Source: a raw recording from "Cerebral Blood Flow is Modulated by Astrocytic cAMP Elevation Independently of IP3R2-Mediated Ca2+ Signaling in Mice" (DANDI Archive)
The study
Astrocytes wrap the brain's blood vessels. The authors ask whether raising astrocyte cAMP changes vessel diameter, and whether this needs calcium release through IP3R2. In test mice, AAV delivers bPAC, an enzyme that makes cAMP under blue light, to cortical astrocytes.

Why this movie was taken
It is one of many recordings, from the comparison group for the bPAC mice; what the control astrocytes carry in place of bPAC is not stated. A male C57BL/6J mouse, about 11 weeks old, under ketamine-xylazine, has its somatosensory cortex filmed from above with a one-photon macroscope (560 nm excitation). Pink Flamindo in astrocytes brightens as cAMP rises; vessels are dark and single cells are not resolved. Left: fluorescence. Right: smoothed change from the first 18 s (mid-grey none, white +12%, black -12%). Blue light is on from 18.9 to 19.9 s; an even flash then is light leaking into the camera. The clip is an excerpt, 0 to 119.2 s, 0.8 s per frame, four raw frames averaged. Motion and bleaching are uncorrected; blood volume, movement and bleaching also alter brightness. Scale not recorded; orientation may be rotated or mirrored.

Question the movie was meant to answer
In a control mouse, does the fluorescence of the cortex or its vessels change after a blue-light pulse, and if so when and where?

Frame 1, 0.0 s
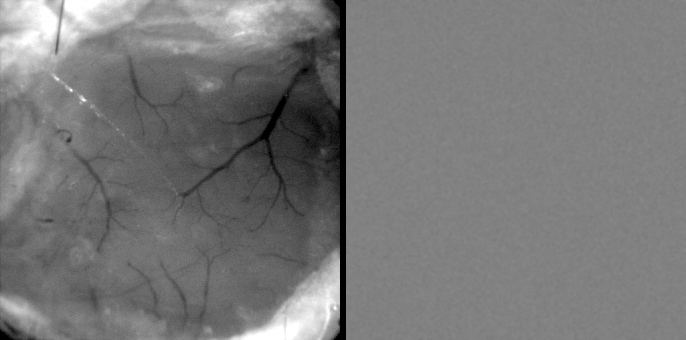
The astrocytes of the somatosensory cortex are at rest here, about 19 s before the blue pulse. Pink Flamindo in their cytoplasm gives the diffuse glow between the vessels, pooled from many unresolved cells and varying with expression, depth and illumination as well as cAMP, so this single frame cannot give a cAMP level. The surface vessels stand out dark because blood carries no sensor and its haemoglobin absorbs strongly near 560 nm. A thick trunk divides into tapering branches and smaller trees spread across the rest of the cortex; shape alone does not tell arteries from veins.

In living cortex, astrocyte endfeet sheathe arterioles and capillaries. Noradrenaline and other signals raise astrocyte cAMP through Gs-coupled receptors and adenylyl cyclase, and phosphodiesterases remove it. Smooth muscle and pericytes set vessel calibre, and astrocytes may influence them. In test mice, bPAC would make cAMP under blue light. This control asks what light alone does: any later change would have to come from light or heat, spontaneous astrocyte or vascular activity, blood volume, sensor photophysics or movement.

For now the change map is evenly grey, including over the vessels, so neither tissue signal nor vessel outlines depart detectably from baseline.

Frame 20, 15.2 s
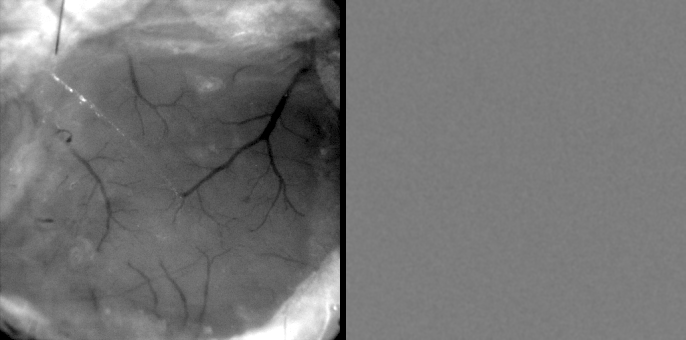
The astrocytes and vessels stay at rest through the 15 s before the pulse. The change map remains almost uniformly grey, with no patch, wave or vessel outline emerging, and the trunk and its branches keep their course and apparent width. The faint overall darkening by 15.2 s is hardly more than the flicker between frames. Being even across the field, it would fit slight bleaching or lamp drift better than a local fall in cAMP.

A steady pooled signal suggests that cAMP production and breakdown are roughly balanced, though small or unsynchronised changes in single astrocytes would average out. The anaesthetic probably helps: xylazine, an α2-adrenergic agonist, is known to suppress locus coeruleus firing, and so the noradrenaline that would raise astrocyte cAMP.

These seconds also form the map's own reference, so they show stability, not an absolute level. Fine diameter changes could still escape at this resolution.

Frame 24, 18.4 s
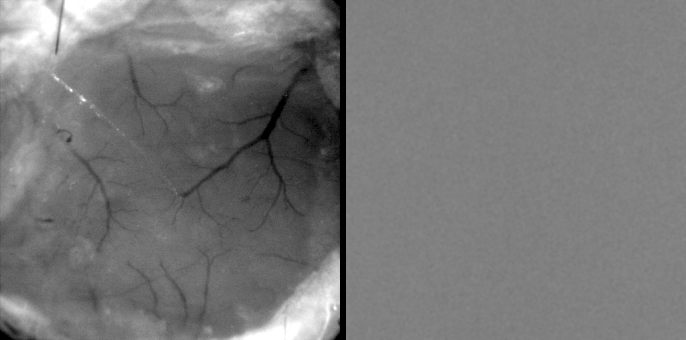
The astrocytes and surface vessels are still at rest in these last frames before the pulse. The change map shows no visible patch or vessel outline, and the trunk and its branches keep their course and apparent width. No spontaneous astrocyte wave or large vascular swing is therefore under way as the light arrives.

One very small local change is already present. Two pale marks beside the curled vessel, about 0.2% above their surroundings, emerge in the few seconds before the pulse when frames are averaged. They could reflect a slight loss of blood there, but whatever their cause, the light did not start them.

The faint darkening at 15.2 s has not deepened; the map is, if anything, a touch lighter at 18.4 s, by about 0.3%. Bleaching, which I suggested earlier, should only accumulate, so small fluctuations in lamp output or camera signal now fit better. The lightening is too small and uniform to read as rising cAMP, and this close to the pulse a trace of leaked blue light cannot be excluded.

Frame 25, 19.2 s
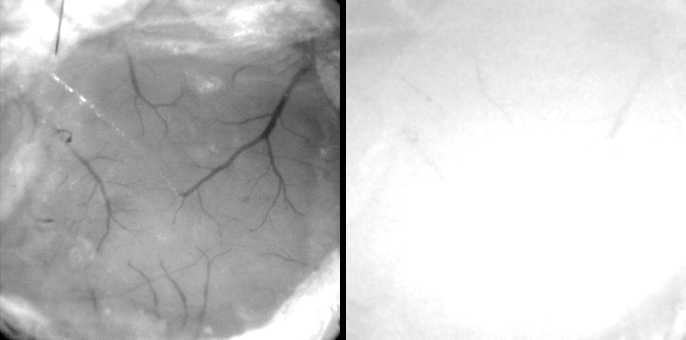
The blue pulse has reached the cortex, and this jump is best read as its light entering the camera, not as astrocytes making cAMP. Brightness rises within one frame by about 15% in central cortex, but also by about 10% in the darkest corner of the field, and the bright margins outside the cortex lighten too. A signal from cortical astrocytes should not reach all those places at once.

The flash is not quite even: it is strongest over central cortex, probably following the blue beam. The trunk's branches and other vessels gain about a tenth less than the tissue beside them. Haemoglobin also absorbs blue light, so some of the added light has probably passed through tissue, as backscatter or blue-excited fluorescence. These outlines need not mean dilation, as the vessels keep their course and apparent width.

A small astrocyte response would be hidden now. The slight, uniform lightening at 18.4 s may have been the first trace of the leak.

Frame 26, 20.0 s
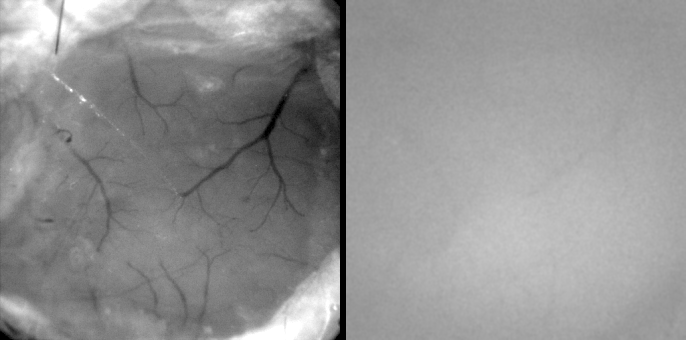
The cortex has lost most of its added brightness within 0.8 s, as expected for light that stops with the pulse and too fast for astrocytes to clear newly made cAMP. The change map now sits about 5% above baseline in central cortex, where the flash was strongest, and about 2% above it in the margins.

Part of this remainder is the pulse's tail, because the pulse ended at 19.9 s and even the darkest corner of the field is still lighter. A tail alone, however, should keep the flash's own pattern. Central cortex instead stands out more from its surroundings than it did during the flash, so roughly 40% of the central remainder must come from the tissue. Its fairly distinct oblique edge, roughly continuing the line of the trunk's lower branch, fits uneven sensor expression or the edge of the blue beam.

Blue light can briefly brighten sensors built on mApple, as Pink Flamindo is (PMC5544736), without any change in what they sense: in the mApple-based calcium sensor R-GECO1 the effect decays with a half-life of 0.6 to 0.9 s (PMC3586699). Photoactivation is therefore a good candidate, though a cell response is not yet excluded. The vessels keep their course and apparent width, so no dilation is visible.

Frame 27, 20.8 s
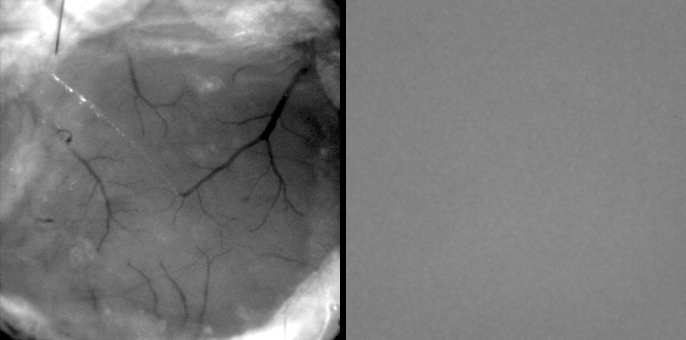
The cortex is back almost to its resting brightness 0.9 s after the pulse ended, but a short-lived tissue signal remains. Central cortex is still about 0.8% above baseline, while the margins are within about 0.1%. Leaked light has therefore gone, and what is left comes from the tissue.

This is best explained by photoactivated Pink Flamindo relaxing. The central excess that could not be put down to the pulse's tail was about 2.5% at 20.0 s, so it has fallen about threefold in one frame, close to the sub-second half-life reported for R-GECO1. A cAMP rise would be expected to hold for longer as phosphodiesterases work against it: in a bPAC mouse from the same study, a 1 s pulse leaves the cortex about 18% brighter at this same moment.

The trunk and branches keep their course and apparent width, and no vessel outline is evident by eye in the map. It is still early: vascular responses, and any slow cAMP change, could take several more seconds to appear.

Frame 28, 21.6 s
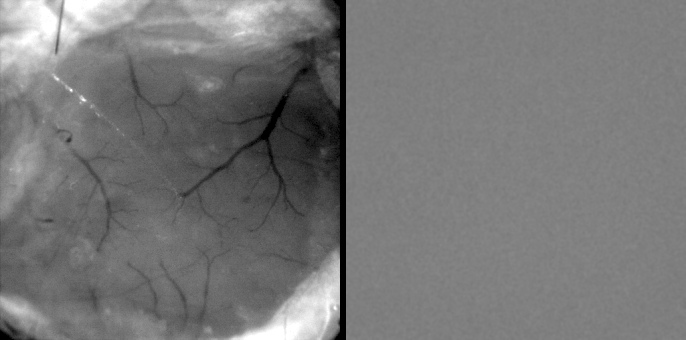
The cortical astrocytes are back at their resting signal 1.7 s after the pulse ended, with no sign that the light set off a cAMP rise. The extra brightness over central cortex at 20.8 s has faded from about 0.8% to little more than 0.1%, leaving the change map essentially mid-grey.

The trace at 20.8 s was well above ordinary flicker and confined to the cortex that had received the strongest flash. Leak cannot explain it, since the light had stopped. Its loss over a second or two fits photoactivated Pink Flamindo relaxing to its dark-adapted state. Newly made cAMP is less likely, because it would probably still be building or holding at this point rather than disappearing.

The trunk and its branches keep their course and apparent width, and no vessel outline appears in the map, so no early change in calibre or local blood volume is detectable. Slower responses remain open.

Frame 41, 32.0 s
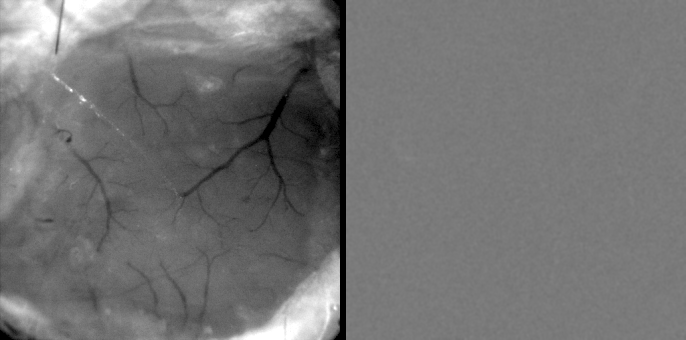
The astrocytes show no cAMP rise in the 12 s after the pulse. That is long enough to matter: in a bPAC mouse from the same study, the cortex is still about 17% above baseline at this time. Here, Pink Flamindo brightness instead slips gradually, to about 0.5% below baseline.

This decline is nearly even and includes the margins outside the cortex and the darkest corner of the field, so lamp or camera drift, or slow bleaching, explains it better than falling astrocyte cAMP. Greater capillary blood volume could also darken tissue through haemoglobin absorption, but should spare those margins.

The trunk and branches keep their course and apparent width. Blue light alone has dilated surface arterioles in mice without light-sensitive proteins, under ketamine-xylazine and above an energy threshold (PMC5290324), but no such widening is visible here. The pale marks beside the curled vessel opposite the trunk persist, 0.3 to 0.4% above their surroundings. They were present before the pulse and have no dark partner of the kind a shift would give, so a slight local loss of blood or of overlying shade is possible; they are not evidence of a response to the light.

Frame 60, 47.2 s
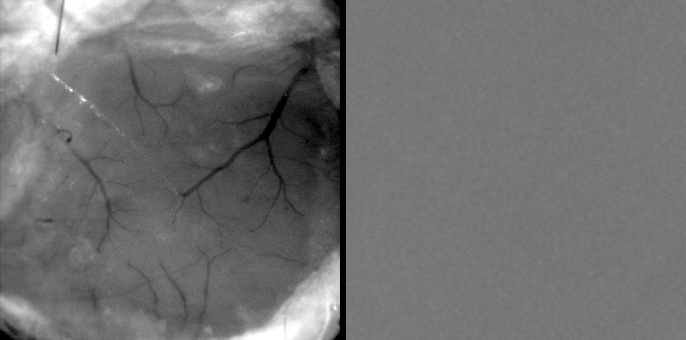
The astrocytes still show no cAMP rise 27 s after the pulse, and the vessels show no delayed dilation. Pink Flamindo brightness only continues its slow slide, to about 0.8% below baseline. No patch or wave emerges. A slow rise smaller than this decline could be masked, but it would have to be nearly uniform to leave no pattern.

The continued decline, shared by the margins outside the cortex, further favours lamp or camera drift, or bleaching, over astrocytes losing cAMP, though these cannot be told apart without an unpulsed recording.

The trunk and branches keep their course and apparent width. Neither heat nor light from the pulse has therefore caused a visible vascular change in the period when a slow, blood-volume-linked response might be expected. The pale marks by the curled vessel are still there when neighbouring frames are averaged, the longer one near its strongest at 0.4 to 0.5% above its surroundings. They remain confined to that corner of the cortex, where the blue flash was not strongest.

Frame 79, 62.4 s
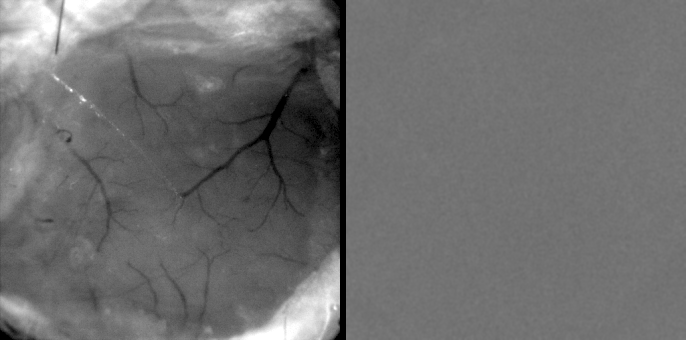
The astrocytes still show no pooled cAMP rise 42 s after the pulse, and the vessels remain at their resting calibre as far as this resolution can tell. Pink Flamindo brightness only continues its slow, nearly even slide, to about 1.2% below baseline, with no patch or wave.

The slide is steadier after the pulse than before it, but it shows no recovery, and in a repeat recording of the same mouse a similar slide begins only some 15 s after the light. That fits lamp or camera drift, or bleaching, better than a transient fall in astrocyte cAMP or a blood-volume response.

When several seconds are averaged, the trunk, its branches and the other trees now stand out as very faint pale lines, less than 0.1% lighter than the tissue beside them. They are lines where fading sensor light contributes less, which is enough to explain them; dilation would instead tend to darken the vessels and their edges. The lines do not exclude a minute loss of blood.

The vessels also show no slow rhythmic swing. Arterioles in other work often oscillate near 0.1 Hz (vasomotion), and large swings should make the vessel edges flicker in the map; here any such oscillation is too small to see.

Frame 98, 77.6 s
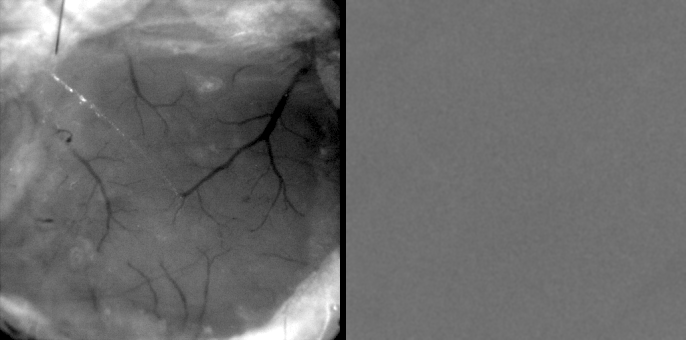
The astrocytes and vessels show no response between 42 and 58 s after the pulse. The pooled Pink Flamindo signal slips a further 0.2%, to about 1.4% below baseline. The slope is a little over half that of the preceding 20 s. The change map stays nearly even, without a patch or wave, and the trunk and its branches keep their course and apparent width. The vessels' pale lines in averaged frames are no stronger than before.

The slide is therefore slowing, at least for now. Bleaching can slow as the most exposed sensor is used up, and a lamp can settle, so neither explanation is excluded. A late, uniform cAMP rise offsetting continued bleaching is possible in principle, but nothing here supports it. Nearly a minute without a local response makes a delayed effect of the light on pooled astrocyte cAMP or surface-vessel calibre less likely, although small changes in single cells or endfeet would remain unresolved.

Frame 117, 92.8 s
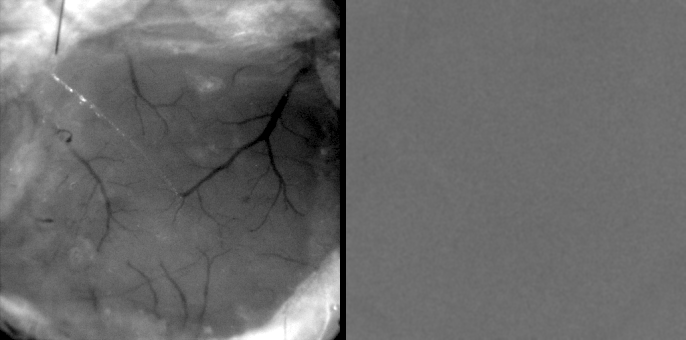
The astrocytes still show no pooled cAMP rise, and the surface vessels no change in calibre, up to 73 s after the pulse. Pink Flamindo brightness has fallen a further 0.3% since 77.6 s, to about 1.7% below baseline, with a small flicker on the way but no sustained recovery, as drift or bleaching would predict. The trunk and its branches keep their course and apparent width, and their outlines in averaged frames stay at about 0.1%, too faint to suggest constriction.

One small dark feature has become visible: a spot in the pale tissue at the cortical margin, beyond the curled vessel, now about 0.6% darker than its surroundings. It has deepened gradually rather than appearing at once, and neither spreads nor follows a visible vessel. The tissue there has hardly moved, and the spot has no bright partner of the kind a shift would give. A small local change in blood or in something lying on the tissue is possible, but nothing ties it to the light or to astrocyte cAMP.

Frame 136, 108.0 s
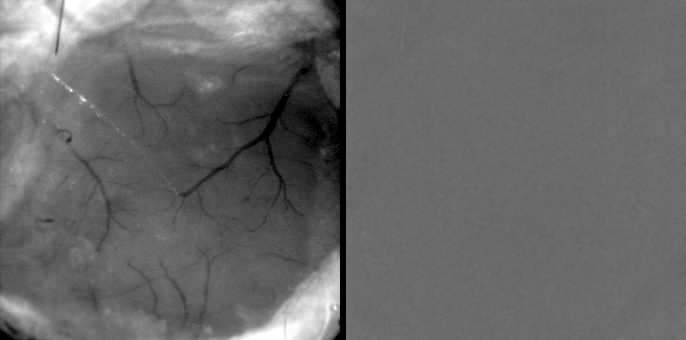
The astrocytes still show no pooled cAMP rise 88 s after the pulse, and the surface vessels keep their course and apparent width. Pink Flamindo brightness is about 1.9% below baseline, some 0.2% lower than at 92.8 s, so the slow decline has not levelled off. It still has no recovery phase, as bleaching or drift would predict.

The decline reaches about 2.0% in central cortex, 1.9% in the outer margins and 1.7% in the darkest corner of the field. So much loss outside the cortex argues against astrocytes losing cAMP or the cortex filling with blood as its main cause. The small central excess could be bleaching of sensor.

A faint pale line runs along the thin dark strand overlying the margin, with a darker line on its other side, so the strand itself has shifted very slightly. The cortex has not moved with it. The tiny dark spot beyond the curled vessel persists, about 0.7% darker than its surroundings and without such a paired edge, so the strand's movement does not explain it. The vessels show only their very faint pale outlines in averaged frames, about 0.1%, which give no sign of dilation.

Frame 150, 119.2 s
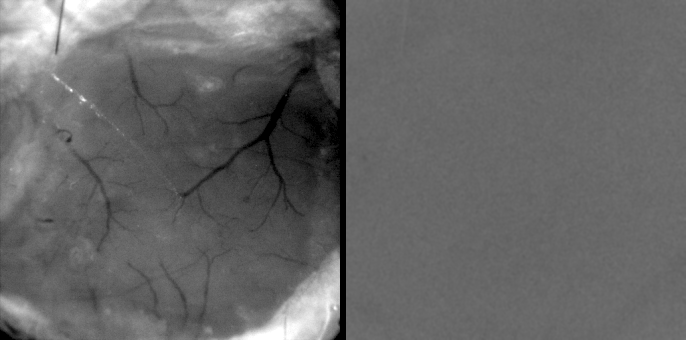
The astrocytes and surface vessels end the excerpt without a visible response, 99 s after the pulse. Pooled Pink Flamindo signal is about 2.2% below baseline, 0.3% lower than at 108.0 s, and nearly even: about 2.4% down in central cortex and 2.2% in the outer margins. The trunk and branches keep their course and apparent width; their faint pale outlines in averaged frames, about 0.1%, have not grown. The line along the strand and the dark spot beyond the curled vessel remain, without spreading.

In this control cortex, the clear changes locked to the light were the flash and a brief central afterglow, gone within two seconds of the pulse ending and probably photoactivated sensor. The slow decline that followed fits lamp or camera drift, with some bleaching, best. Blue light or its heat alone therefore produced no detectable rise in pooled astrocyte cAMP or change in vessel calibre. A uniform rise smaller than the drift, signals confined to single cells or endfeet, and fine diameter changes could still be missed, and one mouse cannot establish how controls generally behave.

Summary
Cortical astrocytes wrap vessels with their endfeet. They make cAMP through adenylyl cyclase and clear it with phosphodiesterases, while smooth muscle and pericytes set vessel calibre. In this control mouse, pooled Pink Flamindo fluorescence was nearly steady from 0 to 18.4 s, with no visible wave, patch or vessel outline. At 19.2 s, blue light raised brightness across the whole field, by about 15% in central cortex and 10% in the darkest corner. At 20.0 s about 5% remained in central cortex and 2% in the margins; at 20.8 s, 0.8% and 0.1%. This central afterglow, nearly gone by 21.6 s, fits photoactivation of the mApple-based sensor (compare R-GECO1, PMC3586699). Fluorescence then slid almost evenly to 1.4% below baseline by 77.6 s and 2.2% by 119.2 s, without recovering. Lamp or camera drift, with some bleaching, fits this best, because the margins and the darkest corner declined too. The vessels kept their course and apparent width throughout. The astrocytes therefore showed no detectable cAMP rise and the surface vessels no detectable change in calibre. Near-balanced cAMP production and breakdown probably underlies the steady signal, but the movie does not measure either.

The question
Partly answered. The changes clearly locked to the pulse are the flash at 19.2 s, its remnant at 20.0 s, and the central afterglow that fades by 21.6 s. Frames from 32.0 to 119.2 s show only a nearly even decline, with no regional signal that would suggest a response. A bPAC mouse from the same study is about 18% brighter at 20.8 s and 17% at 32.0 s after the same 1 s pulse, so a response of that kind would have been obvious. Averaged late frames show the vessels as pale lines of about 0.1%, also seen in other controls; they fit vessels contributing less of the fading light and are opposite to what dilation would tend to give. Pale marks near the curled vessel began before the pulse. A dark spot at the margin deepened slowly for an unknown reason. Still possible are a uniform rise smaller than the drift, responses in single cells or endfeet, and fine diameter changes, none of which this movie can resolve. One recording also cannot represent all controls.

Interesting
1. Blue light left a tissue afterglow confined to the brightest-lit cortex, falling about threefold in 0.8 s (20.0 to 20.8 s), and vessels gained less light than nearby tissue during the flash. Photoactivated sensor probably explains the afterglow; backscatter, autofluorescence or blue-excited sensor may add to the flash. Moderately sure. Test: repeat the pulse in mice with and without sensor, with the 560 nm light on and off.

2. No dilation followed the light, although blue light alone has dilated surface arterioles in mice without light-sensitive proteins under ketamine-xylazine (PMC5290324). The pulse may have been below that effect's energy threshold, or the change too fine to resolve. The absence of large dilation is fairly secure; the cause is a guess. Test: raise the light dose stepwise while measuring arteriole diameter with two-photon microscopy.

3. One long branch of the trunk stays fairly thick, then ends almost abruptly, and the vessel opposite has a curled end. These could be places where vessels enter or leave the cortex, or where overlying tissue hides them. Low confidence; artery and vein are unidentified. Test: label plasma, image in depth and measure flow direction.

